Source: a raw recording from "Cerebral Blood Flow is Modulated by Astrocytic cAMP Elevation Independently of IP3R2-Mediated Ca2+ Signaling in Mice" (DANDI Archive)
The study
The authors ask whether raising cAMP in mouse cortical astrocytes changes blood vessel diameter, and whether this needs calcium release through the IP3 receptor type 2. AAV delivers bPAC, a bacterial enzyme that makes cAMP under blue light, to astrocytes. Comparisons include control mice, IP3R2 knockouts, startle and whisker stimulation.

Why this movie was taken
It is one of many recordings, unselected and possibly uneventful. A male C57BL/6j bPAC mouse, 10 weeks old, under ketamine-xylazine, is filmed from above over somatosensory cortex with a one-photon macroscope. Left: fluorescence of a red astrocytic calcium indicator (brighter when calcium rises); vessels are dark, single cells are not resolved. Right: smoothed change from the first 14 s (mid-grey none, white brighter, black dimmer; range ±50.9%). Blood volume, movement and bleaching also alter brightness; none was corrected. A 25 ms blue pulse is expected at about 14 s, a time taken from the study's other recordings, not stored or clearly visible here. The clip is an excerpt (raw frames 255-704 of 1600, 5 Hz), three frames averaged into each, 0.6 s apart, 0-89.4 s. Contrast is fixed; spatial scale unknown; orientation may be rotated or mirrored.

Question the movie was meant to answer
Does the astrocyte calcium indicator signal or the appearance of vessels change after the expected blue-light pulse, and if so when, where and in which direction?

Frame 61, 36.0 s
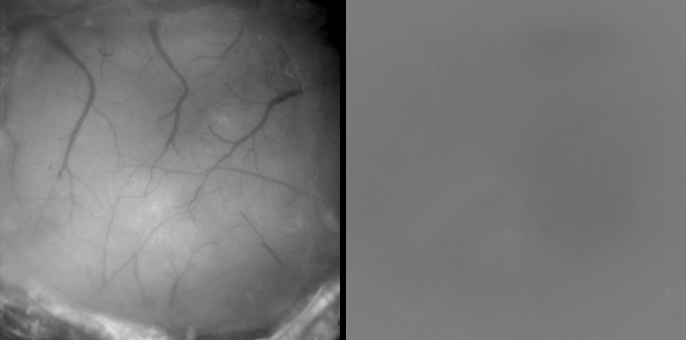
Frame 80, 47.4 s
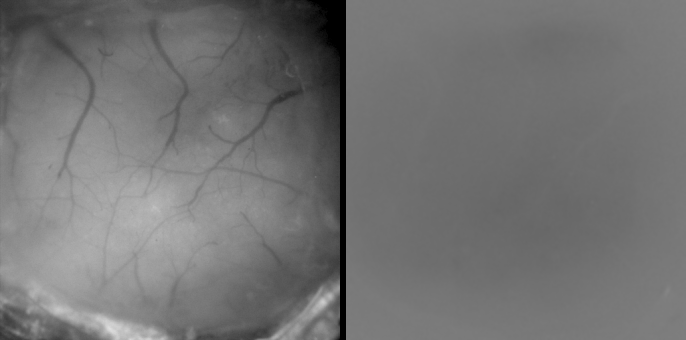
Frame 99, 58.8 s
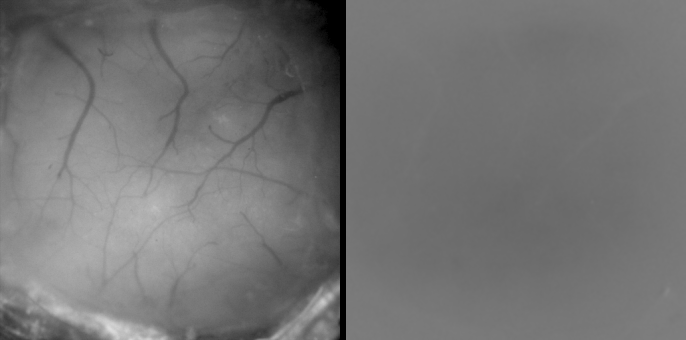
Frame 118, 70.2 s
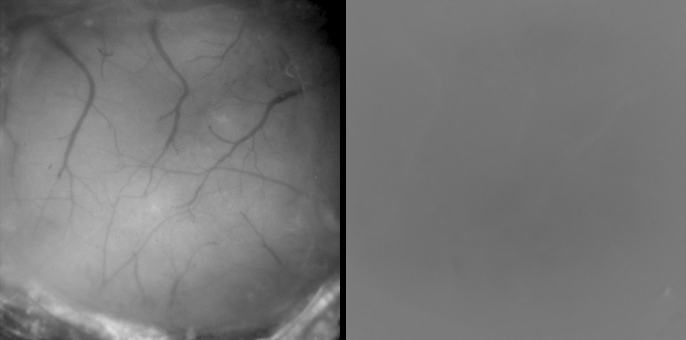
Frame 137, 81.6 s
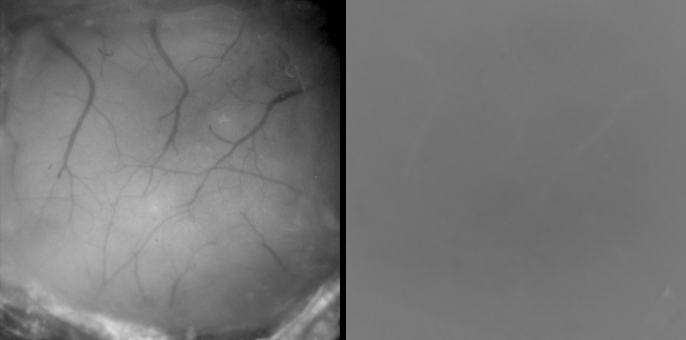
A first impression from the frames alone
The astrocyte signal does not stop at rest but settles about 8% below it for the remainder of the clip. After the transient, the core passes baseline at about 33.5 s, reaches about 8% below by 42-44 s and stays 7-8% down to 89.4 s. It levels off and eases slightly at one stage, and the notes give control dimming as only 2-3% by the end. Steady bleaching alone fits poorly. Calcium held below rest, depleted stores, or extra haemoglobin in unresolved vessels would all fit. Bleaching during the bright phase or indicator photophysics could add to it.

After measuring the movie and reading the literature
Astrocyte glow dips below rest after cAMP flash
In all four recordings from three mice carrying a light-driven cAMP enzyme, but in neither of two control recordings, the astrocyte calcium indicator brightened after the expected blue-light pulse and then fell about 4-9% below its starting level in the most responsive area; whether calcium itself fell was not tested, and by the end of the clip much of the remaining loss could be ordinary fading.

Tests that would settle the cause are missing: no calcium-insensitive reference, haemoglobin channel, pH measure or knockout movie was available. What follows separates a solid brightness feature from its unproven meaning.

Seen. After its large transient the lower cortex crosses baseline at about 33 s, reaches about 8.5% below it at 45-49 s and ends 7.1% below, against pre-pulse variation of 0.35%. Both panels agree, and movement is at most 0.02 px. All four bPAC movies, from three mice, show a transient and then a trough of 4-9% in the responsive area. Neither control, probably one mouse, shows either.

Corrected. The signal does not simply settle. It was fading before the pulse, and because brightness is referred to the first 14 s, that fading lowers every later value. Extended linearly over the central field, it predicts 2.3% loss at 48 s, where 6.3% is observed, but 4.5% at 88 s, where 5.1% is observed. The trough therefore exceeds fading, while an excess lasting to the end is unproven. At 48 s the excess holds in four of four bPAC movies and in neither control.

An internal test points to recovery. In all four bPAC movies, blocks that dipped deeper later rise more or fall less (r -0.61 to -0.93); in both controls the dimmer blocks keep falling faster. Against a strong claim, raw brightness actually rose in most blocks only in the main movie (183 of 195; 71, 46 and 52 elsewhere).

Cause, inferred. The dip follows the local peak even after pre-pulse slope and brightness are removed (partial r -0.86 to -0.94). This ties it to responding tissue, but both measures share the local amount of indicator, so it cannot distinguish calcium from indicator loss. Fading also contributes: dip follows pre-pulse slope after the peak is removed (partial r 0.21-0.81). Extra bleaching in the bright phase should cost under 0.4%. Visible vessels did not widen (0.986-0.995 of baseline, where a 5% enlargement was detected) and lost contrast, which weakens blood absorption but leaves capillaries and oxygenation open.

I favour calcium slightly below its earlier level for tens of seconds, at a little under even odds. Indicator photophysics or pH is next; some red indicators bleach reversibly and this one is unnamed.

The source paper could not be reached; the record does not mention the effect. The nearest paper opened describes an astrocyte refractory period attributed to store depletion. A below-rest trough after a cAMP-evoked transient is what would be new, if a pH- and haemoglobin-controlled repeat confirms it.

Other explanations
1. Indicator photophysics or pH (about 0.27). For: scales with response and indicator amount; R-GECO1 bleaches reversibly and photoswitches, RCaMP does not; the indicator here is unnamed. Against: no step at the expected pulse in controls; the time course is tens of seconds. Not testable here.
2. Haemoglobin at 560 nm (about 0.20). For: cAMP acts on vessels according to the dataset title; capillary volume and oxygenation unmeasured. Against: visible vessel width at 45-57 s is 0.986 (main) and 0.993-0.995 (others), while a 5% enlargement reads 1.043-1.050; vessel contrast falls to 0.94-0.97. The main movie's width falls to 0.981 late, which suggests slight narrowing if anything.
3. Fading alone (about 0.08). For: it was under way before the pulse, correlates with the dip and could account for most of the field-wide loss at 88 s in the main movie. Against: predicts less than half of the trough at 48 s in 4 of 4 bPAC movies; extra bleaching from the bright phase is only 0.07-0.34% at the pre-pulse rate; cannot give the relative recovery.
4. Movement or focus: shift at most 0.02 px; fine contrast falls about 3-5% in all four bPAC movies, as expected if tissue around dark vessels dims. Unlikely.

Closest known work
Nearest: PMC10278990 (passages opened). Cortical astrocytes respond weakly to a second run within 30 s, attributed to emptied stores and inactivated IP3 receptors. Same: a period of altered astrocyte calcium handling after a large response. Different: weaker responses, not fluorescence below rest; locomotion, not cAMP. Left as new: the below-rest trough after a cAMP-evoked transient, if it is calcium.
PMC7068654 (passages opened): resting astrocyte calcium predicts transient size; no undershoot in passages read.
PMC8451082 (passages opened): cites lowered astrocyte baseline calcium after Gi-DREADD; no preceding transient.
PMC12440239 (passages opened): ChR2-driven astrocyte calcium, store depletion discussed; no matching dip in passages read.
PMC10487464 (searched inside): opto-Gq astrocytes; no match for 'undershoot' or 'below baseline'.
PMC6981284 (passages opened): astrocyte calcium and cAMP in vigilance; no match.
PMC7875401 (passages opened): model of ChR2 astrocyte calcium; basal calcium rises with light.
PMC3586699 (passages opened): red indicator bleaching and switching.
PMC11177117 (passages opened): haemoglobin darkening of widefield fluorescence.

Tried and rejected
Right-panel display artefact: rejected, left panel agrees. Averaging, resizing and smoothing: three-frame averaging and spatial smoothing cannot create a trough tens of seconds long, but smoothing raises the block correlations and makes blocks non-independent. The first-14-s reference does matter: fading before the pulse makes every later value lower. Excerpting (raw frames 255-704 of 1600) hides the earlier fading and the later course. Bleaching from the bright phase: rejected as main cause. Visible-vessel dilation: not seen, with a positive control. Pre-pulse fading as sole source of the spatial pattern: rejected (partial r -0.85 to -0.99 after removing slope), but it contributes. A level held 7-8% below rest as a calcium state to 89 s: not supported after allowing for fading. Fixed recovery time constants (36-88 s after control subtraction) are nominal and depend on the control trace.

